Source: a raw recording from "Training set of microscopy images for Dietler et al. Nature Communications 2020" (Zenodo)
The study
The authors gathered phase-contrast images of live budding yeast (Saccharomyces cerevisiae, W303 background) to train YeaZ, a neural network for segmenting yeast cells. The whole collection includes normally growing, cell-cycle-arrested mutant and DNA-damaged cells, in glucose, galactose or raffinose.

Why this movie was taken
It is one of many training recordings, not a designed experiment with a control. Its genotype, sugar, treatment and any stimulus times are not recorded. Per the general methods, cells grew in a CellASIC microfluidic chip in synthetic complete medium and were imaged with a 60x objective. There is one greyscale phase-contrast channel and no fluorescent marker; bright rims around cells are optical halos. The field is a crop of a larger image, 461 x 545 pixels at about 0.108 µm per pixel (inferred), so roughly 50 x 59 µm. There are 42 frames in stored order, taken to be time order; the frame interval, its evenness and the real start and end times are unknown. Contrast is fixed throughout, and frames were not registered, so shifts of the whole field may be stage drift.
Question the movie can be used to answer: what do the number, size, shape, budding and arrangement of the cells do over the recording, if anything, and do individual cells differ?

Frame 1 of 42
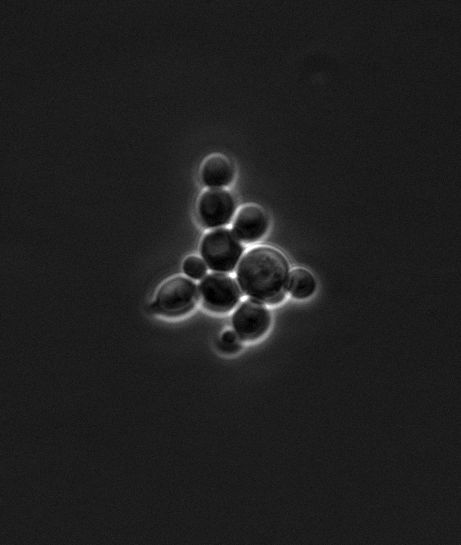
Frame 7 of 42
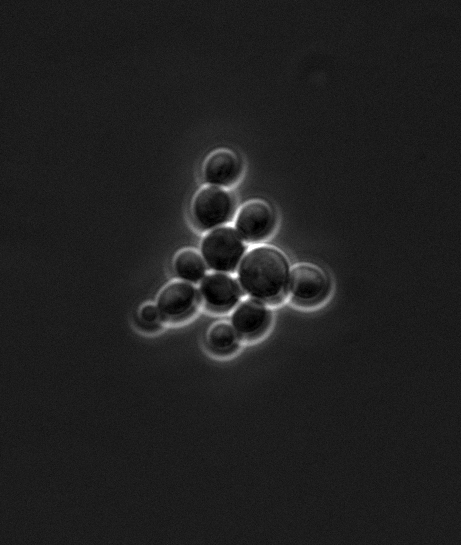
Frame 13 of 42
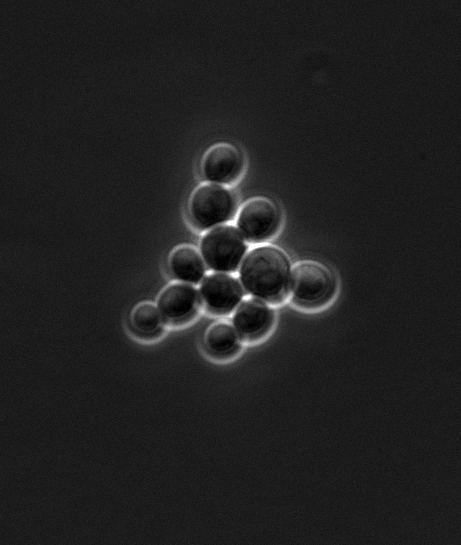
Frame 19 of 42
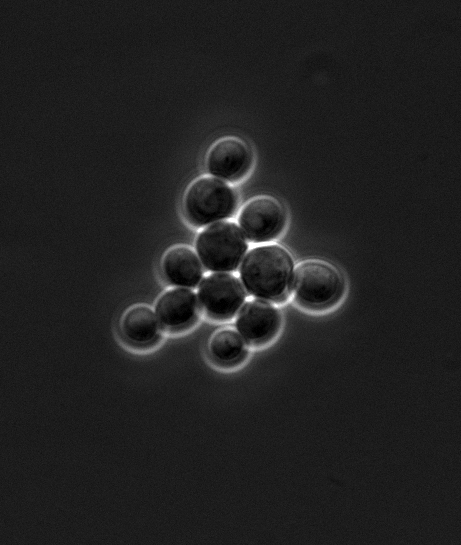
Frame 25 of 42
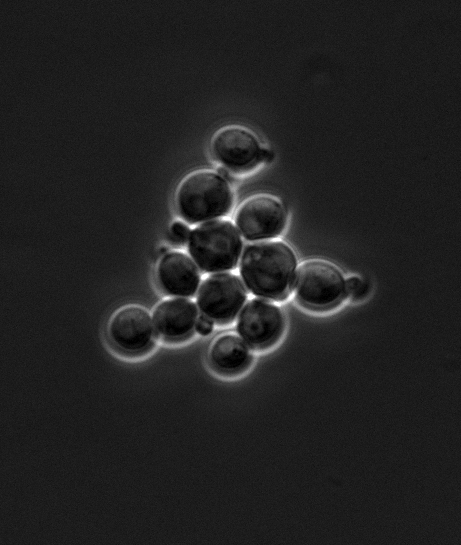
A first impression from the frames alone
A mother-bud pair swells on both sides but never visibly rebuds while its neighbours bud. Seen: the dark tip of frame 1 becomes a full-sized body by about frame 19. From about frame 22 mother and bud both enlarge to roughly 6 µm or more, and no new bud is clear by frame 42. Known: a checkpoint or mitotic-exit block can leave a large-budded cell growing, and a long G1 can also enlarge unbudded cells. Inference: either state fits, and growth moving from the bud alone to both bodies may mark the change. Two cautions apply. The dark contact between the two does not prove a shared cytoplasm, because the largest cell and its right-hand neighbour show a similar dark contact after that neighbour has budded. Also, the bud appearing at about frame 23 touches the lower-left cell, so its assignment to the lower central cell is not certain.

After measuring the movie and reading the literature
Yeast pair keeps swelling while neighbours bud
In one small yeast colony, a mother cell and its grown bud each roughly tripled in volume over the second half of the recording while nine of the twelve cells stopped enlarging; the former bud made no visible bud of its own, but whether the mother did cannot be settled from these images.

Whether the mother rebuds cannot be settled here, because tracing the neck of the bud in the lower gap gave conflicting answers. What can be kept is narrower: both bodies of one pair swell, and one of the two, the former bud, makes no visible bud by frame 42.

At frame 1 the lower-left cell carries a tiny bud. For about eighteen frames the mother does not grow while the bud does, as in any budded yeast. At frame 19.5 (bootstrap 18-20.5) the mother starts to enlarge, and both bodies reach 6.6-6.8 um, about 3.2-fold in volume since frame 20.

No new bud appears in the colony in frames 1-22; then nine appear within about six frames. Nine of twelve cells plateau over frames 24-34 (0.75-1.22-fold at any outline setting). Three swell: the two of this pair (1.70-2.17) and the unbudded lowermost daughter (about 1.6), which buds at about 35. The leftmost size is not unique: another daughter reaches 6.8 um by the end.

For the mother the evidence splits. The gap bud's optical path is darker towards it in 12 of 12 frames, the bud's outline lies nearer to it in 16 of 16, and the attachment angle is steadier about it. These point to the mother having budded. Against that, the bud's first bridge sits on the central cell, the central cell plateaus, and a budded mother that swells would be unlike all nine plateaued cells. The count closes without the mother only if the lower-right cell rebuds after 8-9 frames.

The best explanation is division near frame 19-20 and a long pre-Start interval with continued growth, in the daughter and perhaps in the mother. The burst of budding suggests a trigger that they missed while finishing their cycle; that cause is untested. An undivided, checkpoint-blocked cell remains possible; the persistent dark junction does not decide it, since other grown pairs keep one.

The nearest paper opened, PMC2194624, reports cells that had not finished their cycle failing to bud at the next Cln2 pulse and catching up later. Enlargement of G1-arrested cells is also published. The source paper uses a cln-deleted strain, but this movie's genotype is unrecorded. What is left is one well-measured pair and no new principle. Single-plane images, a chosen crop and a 42-frame end could hide a bud or a later budding, but would not create the threefold growth. Septin, nuclear and Whi5 markers, or more frames, would decide.

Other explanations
1. The LL mother made the gap bud; only its daughter is delayed, about 40%. For: three neck measures (12 of 12 frames; a check, smaller gap in 16 of 16 frames and steadier angle); normal rebudding interval for lower-right. Against: LL would swell 1.7-2.0-fold while budded, against 0 of 9 plateaued cells (0.75-1.22 at any setting); frame-22 bridge and plug lie on central; lower-right also plateaus and has a dark apex where the right-gap bud appears.

2. Undivided large-budded cell (checkpoint or mitotic-exit block), about 17%. For: dark junction to frame 42, growth on both sides, late onset. Against: similar junctions persist at largest/right and right/right-bud, so the junction is not diagnostic; neighbours cycle. It would also require LL not to be the gap bud's parent. Not excluded.

3. Artefact, about 3%. Growth contrast survives three changes of outline settings; no jump or repeat at frames 19-22. Single-plane imaging could hide a bud, and halos or crowding could shift outlines, but not produce a threefold volume change in these two and none in nine neighbours.

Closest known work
Nearest: PMC2194624 (opened). cln1,2,3 MET3pr-CLN2 cells bud in synchrony with Cln2 pulses; with 78-min pulses some small daughters had not finished their cycle, so they and their daughters failed to bud at the next pulse and caught up at the following one (stated as data not shown). Same: a late cell misses a budding wave. Different: genotype and trigger unknown here, only the daughter's failure is certain, no catch-up seen by frame 42. Left as new: a growth curve of one such pair, no new principle.

PMC13721752 (opened): OPTO-Cln2 cells arrested in G1 keep increasing in volume. Same: growth without budding. Different: deliberate arrest of a population.

PMC6303054 (opened): cells blocked from budding grow isotropically; normally most growth goes to the bud. Different: engineered block.

PMC11630823 (opened): DNA breaks give prolonged large-budded arrest; relevant to rival 2. Passages read do not plot mother and bud growth.

PMC6315284 (opened): size control in G1 and the budded phase; background.

PMC2756959 (abstract only): G1 delay in daughters.

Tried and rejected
Dark-path brightness as decisive parentage proof: not decisive, contacts without a bud scored alike; it also could not assign the right-gap bud.
Attachment angle and outline gap: lean to lower-left, too small against controls to decide.
Ellipse fit returned nothing; replaced by closed contours.
Outlines of 'topbud' and 'slbud' slipped to neighbours, not used; leftmost outline fails at frame 22; central loses accuracy in crowding.
Top-bud path values at frames 25-26 (66, 49) were read at the path's end inside the mother, so they are not neck values.
Hidden bud in frames 37-42: none seen. Jump or repeat near 19-22: none.
Earlier confidence of about 75% that the mother is budless: lowered to under 60% after a check.

